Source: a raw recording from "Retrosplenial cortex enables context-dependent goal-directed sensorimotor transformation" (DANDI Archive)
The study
Thirsty head-fixed mice learn to lick for water within 1 s of a 3 ms deflection of one whisker, but only while one of two background noises plays (they alternate every 20 trials); licking after a 10 ms tone is always rewarded. The authors ask how context changes the flow of cortical activity from sensation to movement.

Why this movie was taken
It is one of many sessions imaging the left dorsal cortex through the cleared skull; it was not chosen for what it shows. Awake mouse PB189 carries the calcium indicator jRGECO1a (line inferred): brighter means more neuronal population calcium, though blood volume also alters brightness. Single cells are not resolved. One dF/F panel, each pixel's 25th percentile subtracted, -4.6% (black) to +8.9% (white), without haemodynamic or motion correction. Anterior is right, lateral up, midline along the bottom; the top right corner is outside the brain. Each of 200 frames averages 15 raw frames (0.15 s); 0-29.85 s. Pixels 27.8 µm, enlarged 2x. Pink noise plays (whisker rewarded). Whisker deflections at 2.9 and 25.6 s, tone at 9.7 s; first licks, with water, at about 3.3, 25.9 and 10.0 s. Other movements are not listed.

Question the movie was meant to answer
Does dorsal cortical activity change around whisker deflections, the tone and licking, and if so where and when?

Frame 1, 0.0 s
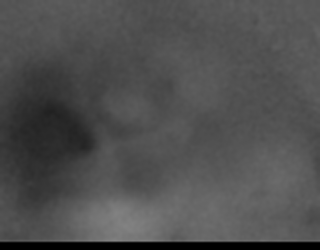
We are looking down on the left dorsal cortex of an awake, thirsty mouse: visual cortex at the posterior end, retrosplenial cortex along the posterior midline, somatosensory cortex including the whisker barrels more laterally, and motor and frontal areas anteriorly. When these populations fire, calcium enters the neurons and jRGECO1a brightens, so each pixel sums many cell bodies and much neuropil.

From other work, a whisker deflection reaches contralateral primary and secondary whisker somatosensory cortex within tens of milliseconds, followed by whisker motor areas (PMC8285666). Licking engages tongue and jaw motor areas and frontal cortex. The tone enters through auditory cortex, which lies posterolaterally within this view. Pink noise makes the whisker worth answering, so the session tests whether a brief touch, or a tone, becomes a lick.

No stimulus has arrived yet, and the cortex shows uneven spontaneous activity. Most areas sit near their own low baseline, while a posterior patch, probably visual cortex, lies about 2-3% below it and posterior midline cortex, probably retrosplenial, is modestly raised. The posterior dip could be reduced firing, but more blood absorbing light would also darken it, and one frame cannot separate them. Neither barrel nor frontal cortex stands out, as expected before the 2.9 s deflection.

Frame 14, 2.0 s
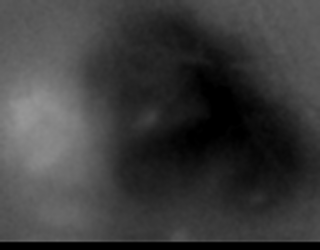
The cortex reorganises itself before any task stimulus: activity probably falls across the sensorimotor areas while visual cortex rebounds. The posterior patch, probably visual cortex, first sinks to the display floor by 0.3 s, returns towards baseline by 0.9 s from its anterior side, and stands about 3% above baseline at 2.0 s. The retrosplenial rise is gone by 0.3 s.

From about 0.9 s a decline builds along the anterolateral cortex. More medial cortex is still slightly raised at 1.7 s, yet by 2.0 s most of the presumed somatosensory and motor territory is 2-4% or more below baseline.

Such abrupt, area-specific reversals favour changing calcium over blood volume alone, which usually shifts over about a second, though blood may contribute. A pause in whisking or other movement could withdraw drive from sensorimotor circuits, but behaviour is not shown. The whisker deflection at 2.9 s may therefore meet a suppressed, still shifting cortex, so any response needs comparing with this moving baseline.

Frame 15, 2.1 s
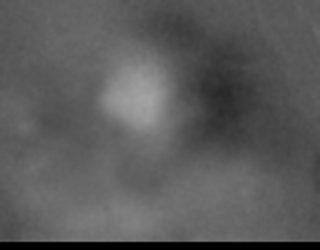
Presumed barrel cortex switches within one frame (0.15 s) from suppressed to strongly active, about 0.8 s before the whisker deflection, so that touch cannot be the cause. A compact patch anterior to visual cortex rises from about 3% below baseline to nearly 4% above. It is broad enough to span much of the barrel field rather than one whisker's column, which suits a burst of whisking or a spontaneous thalamocortical volley, though behaviour is not shown.

Elsewhere the suppression lifts: medial motor and midline areas return to slightly above baseline, while anterolateral cortex stays 2-3% below. Visual cortex drops from about +3% to near zero. Activity may have passed forward, but one step cannot separate a travelling wave from independent changes. Blood is too slow to explain the barrel rise, though the visual fall is fast for jRGECO1a, so brain motion may contribute.

The broad suppression I expected to persist until 2.9 s is already breaking up.

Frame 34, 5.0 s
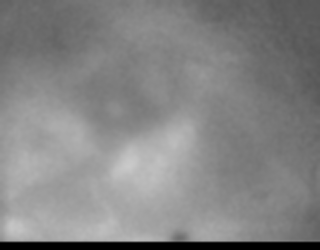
The cortex passes through two short medial flashes, and the second, just after the touch, opens into the licking state. At about 2.25 s, before any touch, limb, trunk and retrosplenial cortex rise together to about +4 to +5%, then fall within 0.15 s. This could be a rebound from the deep trough at 2.0 s or an unlisted movement.

Presumed barrel cortex has sunk to about -3% as the deflection arrives. It recovers to baseline at 3.0 s and about +3% by 3.3 s, with a compact spot at the expected whisker site. That suits touch, but recovery from a dip and the broad rise around it cannot be excluded. Tongue and jaw territory is still low at 3.0 s. Medial areas then reach about +4% at 3.15 s, around or just before the first lick, and anterolateral cortex takes the lead at 3.45 s, near +6%. This suits tongue and jaw drive plus sensory return from mouth and water, which cannot be separated.

The anterior state then fades, while limb cortex brightens at 3.9-4.35 s, dips, and returns to about +5% at 5.0 s as visual cortex rises. Body movement or arousal probably drives this. Brain-edge marks from about 3.3 to 4.2 s suggest motion adds to the signal.

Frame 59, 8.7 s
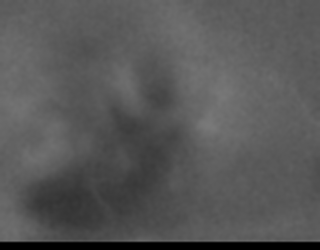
Limb and trunk somatosensory cortex, as presumed earlier, holds a strong active state for more than 2 s, in two surges, and then shuts off. The focus next to the barrels climbs from about +5% at 5.0 s to the display ceiling by 5.9 s, sags to about +4 to +5% near 6.5 s, and returns to the ceiling at 6.8-6.9 s, strongest at its anterolateral end, probably forelimb cortex. Retrosplenial and medial motor areas rise and fall with both surges. The focus fades from about 7.5 s and no longer stands out by 8.1 s, a fall compatible with firing stopping and jRGECO1a clearing, whose half-decay in mouse cortex is about 0.4 s (PMC4846379). Limb or postural movement in two bouts, with its sensory return, would explain this better than arousal alone, which should spread more evenly, and better than tongue drive, since anterolateral cortex stays far weaker. Grooming or running are guesses.

Visual cortex flares separately, near +6% at 5.3-5.4 s and again at 7.95 s. By 8.7 s almost the whole cortex has quietened, with the former focus and probable retrosplenial cortex about 1% below baseline. Delayed blood inflow may deepen this undershoot. The tone, due at 9.7 s, has not yet played.

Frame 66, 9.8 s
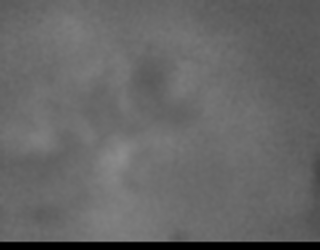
Posterior cortex passes through a brief low-activity state that spreads and clears before the tone. The retrosplenial dip lifts by 9.0 s, while presumed visual cortex and its anterior border fall to about 3-4% below baseline. The trough then drifts posteromedially, shrinks by 9.4 s and is gone by 9.6 s. Such a short, moving dip suggests a withdrawal of spontaneous firing sweeping across visual areas, although sequential local pauses, blood or brain motion could contribute.

Meanwhile anterolateral sensorimotor cortex peaks near +3% at 9.0 s and fades by 9.6 s, so neither the tone nor the rewarded lick caused it; a small movement is one guess. The quietening at 8.7 s was therefore only a pause between shifts.

At 9.8 s, just after the tone, most cortex sits evenly near or slightly above baseline, with a modest focus anteromedial to visual cortex. Presumed auditory cortex has risen from below +1% to about +1.6% and now slightly exceeds its surroundings, which it did not at 9.6 s. That is what an early tone response would look like, but the margin is still within the spontaneous range.

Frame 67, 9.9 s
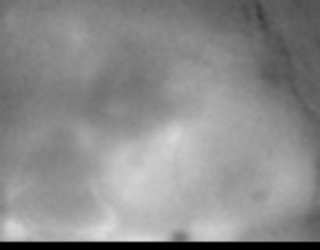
Much of the dorsal cortex switches on together 0.2-0.35 s after the tone, as the mouse moves from hearing to licking. Within one 0.15 s step, presumed limb and trunk somatosensory cortex, with adjoining medial motor cortex, climbs from about +1% to nearly +6%; medial frontal cortex reaches about +4%, and the midline strip, including retrosplenial cortex, is brighter still in places. Presumed barrel and visual cortex rise less, to about 2-3%. Posterolaterally, presumed auditory cortex forms its own small focus at about +3%, standing out from its surroundings more than before, so this is a candidate tone response riding on the broader change.

A rise led medially suits arousal and postural preparation recruited by the tone more than sound input alone, and it resembles the medial rises at 2.25 s, without a listed event, and 3.15 s, after touch. But the first lick, at about 10.0 s, falls inside this averaging window, so preparation, tongue command and early movement cannot be separated. Anterolateral cortex, which took over at 3.45 s, does not lead here, perhaps because this is earlier in the lick.

So abrupt a rise favours calcium over blood inflow, but dark lines along the anterolateral brain edge suggest brain motion, making the edge and midline signals less certain.

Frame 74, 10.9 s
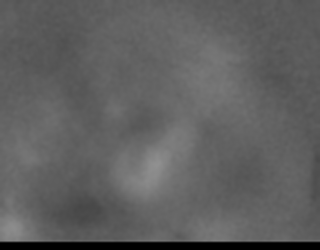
The sensorimotor cortex passes its activity peak forward and laterally once licking begins, then releases it. The limb and trunk area falls from nearly +6% to about +3% by 10.2 s, while anterolateral cortex, probably tongue and jaw territory, becomes the leading broad region at about +4%. Presumed barrel and posterolateral cortex have by then dropped towards baseline, so the auditory focus was brief. This repeats the whisker-trial order, medial then anterolateral, and supports the idea that 9.9 s was simply too early for anterolateral cortex to lead. Tongue command and mouth feedback remain inseparable.

That activity wanes from 10.5 s. Limb cortex then has a separate burst, as it did 0.6-1.0 s after the first whisker-trial lick: its probable forelimb end brightens at 10.7 s, the peak lies posteromedially at about +4% by 10.8 s, and it is already fading at 10.9 s. A brief limb or postural adjustment could recruit body-map zones in turn. Elsewhere, cortex settles near baseline, except for a shallow dip near retrosplenial cortex. The brain-edge marks fade too, so licking-related brain motion probably contributed there.

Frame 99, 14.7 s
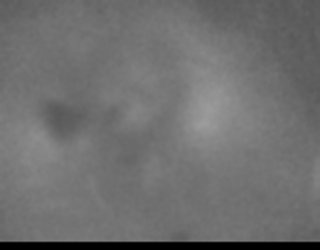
Between the tone trial and the next deflection, the cortex keeps generating large activity shifts of its own. Presumed visual cortex flares first, to about +4% at 12.2 s, then quietens by 12.9 s, when presumed barrel cortex holds a modest focus. By 13.5 s activity has broadened there and gained a second focus further anteriorly, near the forelimb and motor border.

Visual, barrel and limb and trunk cortex are then active together at 14.1 s, at roughly +3 to +5%, and visual cortex goes on to peak near +6% at 14.25 s, while most frontal and retrosplenial cortex stays near +1 to +2%. With no listed stimulus or first lick, whisking or body movement is a plausible driver, but a spontaneous volley is possible; marks at the anterolateral edge suggest brain motion adds to it.

By 14.7 s that state has collapsed and the anterior focus leads again at about +3%. A small pocket of visual cortex dips, much as at 11.6 s, suggesting a recurring local pause in firing, although blood could contribute.

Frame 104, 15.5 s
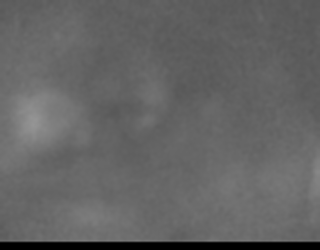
Activity shifts from anterior to posterior cortex in about 0.7 s, with no listed stimulus or lick to drive it. The focus near the forelimb and motor border holds to 14.8 s, then fades as presumed barrel cortex builds from 15.0 s to about +4% at 15.2 s. Barrel cortex collapses by 15.3 s, leaving a small focus at the anteromedial border of visual cortex, possibly a higher visual area. By 15.5 s presumed visual cortex itself leads at about +3%, while most sensorimotor cortex has settled near +1%.

This roughly reverses the visual-to-barrel-to-anterior order seen from 12.2 s, so spontaneous activity follows no fixed direction here. The foci seem to take turns rather than move as one smooth front, so long-range cortical connections or shared thalamic drive could link them, though unlisted whisking could explain the barrel burst.

The visual pocket deepens slightly at 14.8 s and is lost by 15.0 s, before the flare over much of the same territory. That speed favours a brief firing pause over blood, although brain motion could contribute.

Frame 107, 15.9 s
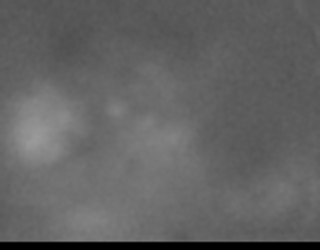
Medial cortex flashes into a shared active state for about 0.3 s, with no listed stimulus or first lick. Probable retrosplenial cortex leads at 15.6 s, near +6%, with limb, trunk and medial motor areas at about +3 to +4%. By 15.8 s the peak moves to presumed limb cortex, also near +6%. Visual cortex, already active, climbs to about +5%, while tongue and jaw and presumed auditory territories change least. A compact spot lights in presumed barrel cortex where one appeared after the first touch, so that spot alone does not prove a delivered touch; whisking could drive it.

This medial pattern resembles those at 2.25, 3.15 and 9.9 s, so it need not be specific to touch, tone or licking; unlisted movement or brief arousal could recruit all of them, though a spontaneous volley is possible.

By 15.9 s medial areas are back to about +1 to +2%, faster than jRGECO1a clearance alone would allow with a half-decay near 0.4 s (PMC4846379), so blood or motion may sharpen the fall, although the brain-edge marks seen around licking are absent. Visual cortex outlasts the flash at about +3%, and the barrel spot lingers, suggesting local activity that continues separately.

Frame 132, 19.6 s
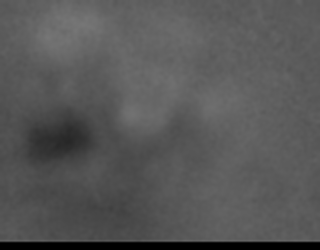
Visual cortex moves from repeated flares into a deep, unstable trough, with no listed stimulus or first lick. Its activity persists at about +2 to +3% to 16.5 s and drops near baseline by 16.8-17.1 s, when a posterolateral focus lights up near presumed auditory cortex, then rekindles by 17.7 s, strongest along its anteromedial border. By 18.5 s the same territory is about 3% below baseline, while presumed barrel cortex stays near or slightly above its own, so this is not a cortex-wide shutdown.

Medial cortex then gives another brief flash at 18.75 s, weaker than earlier ones, with limb, forelimb and retrosplenial areas at about +2 to +3% as the visual trough shrinks. By 19.1 s probable retrosplenial cortex is deepest, near -2 to -3%, with a milder dip across frontal and motor areas. Visual cortex overshoots to about +1.5% at 19.2-19.35 s, then plunges to about -2% again by 19.5-19.6 s, when retrosplenial cortex has largely recovered. These areas are densely interconnected, so linked pauses and rebounds in firing, as in quiet wakefulness, are plausible. Blood inflow after the 17.7 s flare could deepen the first visual trough, but recovery and relapse within about a second argue against blood alone.

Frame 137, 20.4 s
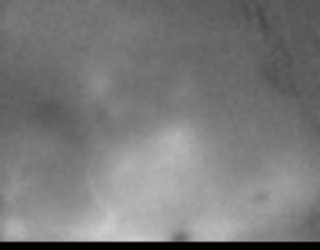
Medial cortex again enters a shared active state, while the pause in visual cortex ends first and more gradually. The visual trough deepens to about -3% at 19.8 s, then drifts posterolaterally and shrinks from 20.1 s, leaving only a weak remnant at 20.3 s. A moving, fading pocket suits a local firing pause passing across visual areas, though blood and brain motion may contribute.

Probable retrosplenial cortex rises next, to about +2% at 20.3 s. Within the following 0.15 s, limb, trunk and medial motor cortex jump from about +1% to about +4 to +5%, and parts of the midline strip are brighter still. Anterolateral cortex rises by only 1-2%.

The pattern closely matches the one at 9.9 s and repeats those at 2.25, 15.6 and 18.75 s, none of which had a listed stimulus or first lick, so it further weakens a tone-specific reading. A startle-like movement, postural shift or arousal pulse could recruit it. Brain-edge marks return with it, as around the licks, so movement is likely here and may inflate the rise.

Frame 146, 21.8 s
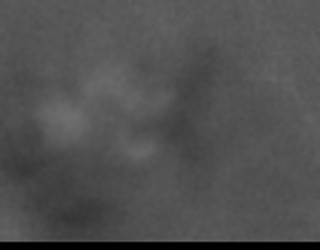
Limb and trunk somatosensory cortex takes over from the broad medial activation, then hands off to lateral and posterior cortex. The broad state still holds at 20.55 s, with midline areas near +5% and visual and anterolateral cortex joining at about +3 to +4%. Limb cortex then keeps rising to about +7% at 20.7 s as the midline strip fades, and peaks near +8% at its probable forelimb end at 20.9 s. A limb or postural movement, with its sensory return, would explain this as it did near 6.9 s. This body-map focus supports real calcium beneath any motion inflation.

Limb cortex nearly halves by 21.0 s and is close to baseline by 21.3 s, faster than jRGECO1a clearance alone should allow, so blood or brain motion may steepen the fall. Visual cortex dips and returns to about +3% at 21.0 s, and the anterior part of presumed barrel cortex reaches about +2% at 21.3 s, then flips to about -1.5% nearby at 21.6 s.

That dip shifts anteromedially into the former forelimb focus by 21.8 s, while posteromedial cortex sinks too. A post-burst firing pause is plausible; blood inflow could deepen the limb dip.

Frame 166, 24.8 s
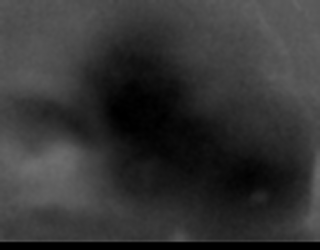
The sensorimotor cortex drops into the deepest low-activity state so far about 2 s before the second whisker deflection, in two plunges with a partial recovery between. Beforehand, anterolateral cortex dips by about 2% at 22.05 s, and a medial flash follows at 22.35 s, with retrosplenial cortex near +3% and limb areas at about +2 to +3%; retrosplenial cortex then dips by 22.8 s and visual cortex leads at about +2% to 23.4 s.

At 23.4 s somatosensory and motor cortex sink together to about 3-4% below baseline in one step. Presumed barrel cortex briefly escapes, near baseline at 23.7 s, but by 23.85-24.0 s the barrel, forelimb and tongue and jaw territories are all at the display floor. Medial areas lift first, slightly above baseline by 24.15-24.3 s, while barrel and visual cortex stay low; partial recovery follows at 24.5 s. At 24.8 s a second plunge takes barrel, limb and frontal cortex near the floor, with medial visual cortex at about +1%.

Synchronised pauses in firing, as in quiet wakefulness, probably explain this, perhaps with whisking stopped. Blood could deepen the troughs but should not swap areas this fast. As before 2.9 s, the next touch may meet suppressed cortex.

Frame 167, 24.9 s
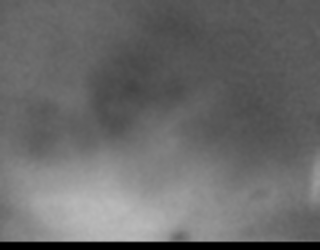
The cortex leaves its trough in a single 0.15 s step, and medial areas overshoot into activity about 0.7 s before the second whisker deflection, so touch cannot be the cause. Probable retrosplenial cortex and adjoining medial visual cortex lead at nearly +5%. Limb, trunk and medial frontal areas swing from 3-4% below baseline to about +2%, while presumed barrel cortex recovers only to just below baseline.

This is another of the medial flashes, and the third without a listed event to follow a sensorimotor dip within about 0.3 s, after 2.25 and 22.35 s. That pairing favours a rebound volley or an arousal pulse ending a synchronised pause over a stimulus response, though a movement could do both. Blood is too slow for this, and the brain-edge marks seen around licking are absent, so motion need not explain it.

The suppression I expected the touch to meet has largely lifted, much as at 2.1 s, although there barrel cortex led and the medial flash came one step later.

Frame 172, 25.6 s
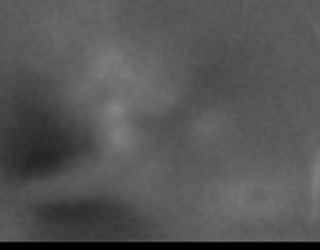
Presumed barrel cortex becomes active just after the whisker deflection and before the first lick at about 25.9 s, a candidate touch response like the one at 3.0-3.3 s. The medial flash fades first: limb cortex briefly leads at about +3% at 25.1 s, then probable retrosplenial cortex falls to about -2% by 25.2 s. The barrel trough deepens at that point, but shrinks from 25.4 s while visual cortex sinks to about -3% by 25.5 s.

In the current frame barrel cortex reaches about +2%, as does presumed secondary whisker cortex, with a compact spot at the expected whisker site, another just medial to it, and a faint new focus anteriorly. In a related task, touch first excited primary and secondary whisker somatosensory cortex while tongue and jaw areas dipped (PMC8285666); here tongue and jaw territory merely stays flat. The anterior focus lies nearer that territory than the more medial whisker motor area, so calling it a touch relay is a guess. Barrel cortex was already rebounding, its spontaneous swings have been larger, and the same spot lit at 15.75 s without a listed touch, so this cannot prove a sensory response.

The release from suppression at 24.9 s was brief posteriorly, since visual and retrosplenial areas remain low as the touch arrives.

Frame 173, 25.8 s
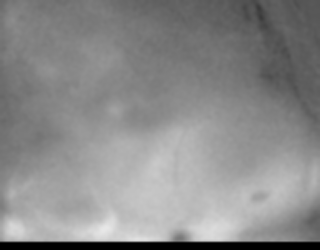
The cortex changes within 0.15 s from a local, barrel-centred pattern to a broad active state led medially, as touch gives way to licking. Limb, trunk, medial motor and medial frontal areas climb from about +1% or less to about +5%, and probable retrosplenial cortex swings from about -1% to nearly +6%. Presumed barrel cortex gains only 1-2%, so its candidate touch focus no longer stands out, although the compact spot persists faintly. Visual and anterolateral cortex reach only about +2 to +3%.

This medial flash resembles those at 3.15 s after the first touch and at 9.9 s after the tone, all about 0.2-0.4 s after the stimulus. Touch and tone therefore probably converge on a shared state of arousal, lick preparation or early movement, but the first lick falls in this window, and similar flashes occurred without a listed stimulus. Anterolateral cortex, probably tongue and jaw territory, again does not lead this early. Dark lines along the brain edge return, as around the earlier licks, so brain motion may inflate the rise.

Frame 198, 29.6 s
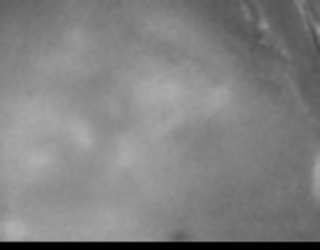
The cortex passes from a licking-related state to a strong, confined limb state, then releases it. Limb cortex still peaks at 25.95 s, but by 26.4 s, about 0.5 s after the first lick, the medial flash has faded and anterolateral cortex, probably tongue and jaw territory, leads at about +4%, while presumed barrel cortex falls towards baseline. This order, medial then anterolateral, now follows all three listed events, linking that area to ongoing licking, although command and mouth feedback remain mixed.

Limb cortex has a first short burst at 26.7-26.85 s, near +5%, sags to about +3% at 27.0-27.15 s, then builds to the display ceiling at its probable forelimb end by 27.9-28.2 s and stays strong at 28.9 s. Its sharp border with barrel cortex and persistence beyond a second favour real, body-map calcium over brain motion. A limb burst 0.6-1.0 s after each first lick suggests paw or postural movement around drinking, but similar activity near 20.9 s had no listed lick.

Visual and barrel cortex rise to about +4 to +5% from 28.95 s as the limb focus falls, and lead at about +3% by 29.6 s. Movement may have stopped, but strong brain-edge marks suggest brain motion adds to this change.

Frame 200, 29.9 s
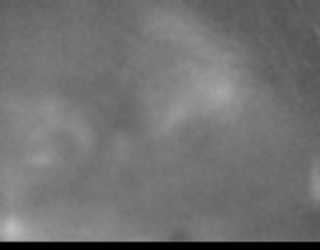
The cortex ends the movie by narrowing from broad visual and barrel activity to a band along the anterior side of presumed barrel cortex, peaking near the forelimb and motor border. That focus stands at about +4% at 29.7 s and persists slightly weaker, while visual, posterior barrel and medial areas fall from about +3% to +1 or +2%. Its location resembles the foci at 13.5 and 14.7 s, so a small limb, face or whisking movement is plausible, though spontaneous activity could do the same. The broad fall accompanies fading edge marks, so brain motion probably inflated the pattern at 29.6 s; the bright posterior midline spot may be vascular.

Over the session, medial areas rose within about 0.4 s of both touches and the tone, and anterolateral cortex took over after all three first licks. Compact barrel and auditory foci accompanied the touches and the tone. Similar medial flashes, larger barrel swings and the same barrel spot without listed events mean these few trials cannot isolate sensory responses from movement or arousal.

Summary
Dorsal cortex of this awake mouse works as linked sensory, motor and association areas. jRGECO1a reports their summed calcium, mixed here with blood and motion signals. Activity rarely rested. Sensorimotor areas sank by 2.0 s, presumed barrel cortex burst at 2.1 s and medial areas flashed at 2.25 s, all before any touch. After the first deflection (2.9 s) barrel cortex rose from a dip with a compact spot (3.0-3.3 s), medial areas flashed (3.15 s), and anterolateral cortex, probably tongue and jaw territory, led at 3.45 s. Limb cortex surged twice, near 5.9 and 6.8 s. After the tone, medial areas and a small auditory focus rose at 9.9 s, and anterolateral cortex led by 10.2 s. Without listed events, visual, barrel and limb areas took turns, medial flashes came at 15.6, 18.75, 20.4 and 22.35 s, and a deep trough held sensorimotor cortex at 23.4-24.8 s until another flash at 24.9 s. Around the second touch, a modest barrel rise (25.6 s) preceded a medial flash (25.8 s), anterolateral activity (26.4 s) and a sustained limb state (27.3-29 s).

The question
Partly. Activity changes around these events in a repeated order, but causes cannot be separated. Medial cortex rose 0.2-0.4 s after both touches and the tone (3.15, 9.9, 25.8 s), then anterolateral cortex led about 0.15-0.5 s after all three first licks (3.45, 10.2, 26.4 s); command and mouth feedback remain mixed. In another mouse of this study, a similar medial rise followed one whisker deflection without a lick response and came before late licks in two trials, so licking is not required. Yet such flashes also occurred six times here without listed events. Touch evidence is suggestive: both touches brought a barrel rise with a spot at the expected whisker site, but from a rebounding baseline, and the spot also appeared without touch. Presumed auditory cortex stood out from its surroundings most at 9.9 s, just after the tone, and did so more strongly after a tone in another session of this mouse. Three trials, 0.15 s averaging, uncorrected motion and blood, and no comparison with the other noise limit the answer.

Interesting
1. Medial cortex flashed about nine times (2.25, 3.15, 9.9, 15.6, 18.75, 20.4, 22.35, 24.9, 25.8 s), six without listed events. This could be a shared arousal or movement-onset state. I am confident it recurs. Brain-edge motion marks accompany the lick-related flashes and 20.4 s, but not most of the others, and a calcium-insensitive control mouse, which was not licking, showed no steps of this size. Pupil and body video, with motion registration and a reference channel in this mouse, would test it.

2. Sensorimotor cortex sank before both deflections (2.0 s; 23.4-24.8 s), and each trough ended in a medial flash before touch (2.25, 24.9 s). This could be synchronised quiet wakefulness followed by rebound, perhaps from stillness while waiting. The troughs are clear; a link to waiting is a guess from two trials. Aligning many trials to stimulus time, with whisker video and field potential recordings, would test it.

3. Limb cortex burst 0.6-1.0 s after each first lick (3.9-4.35, 10.8, 26.7-26.85 s), and a longer limb state followed on both whisker trials (5-7.5 and 27.3-29 s), suggesting paw or postural movement. Confidence is moderate, since 20.9 s had no listed lick. Paw tracking, limb-evoked maps and comparing rewarded with unrewarded licks would test it.

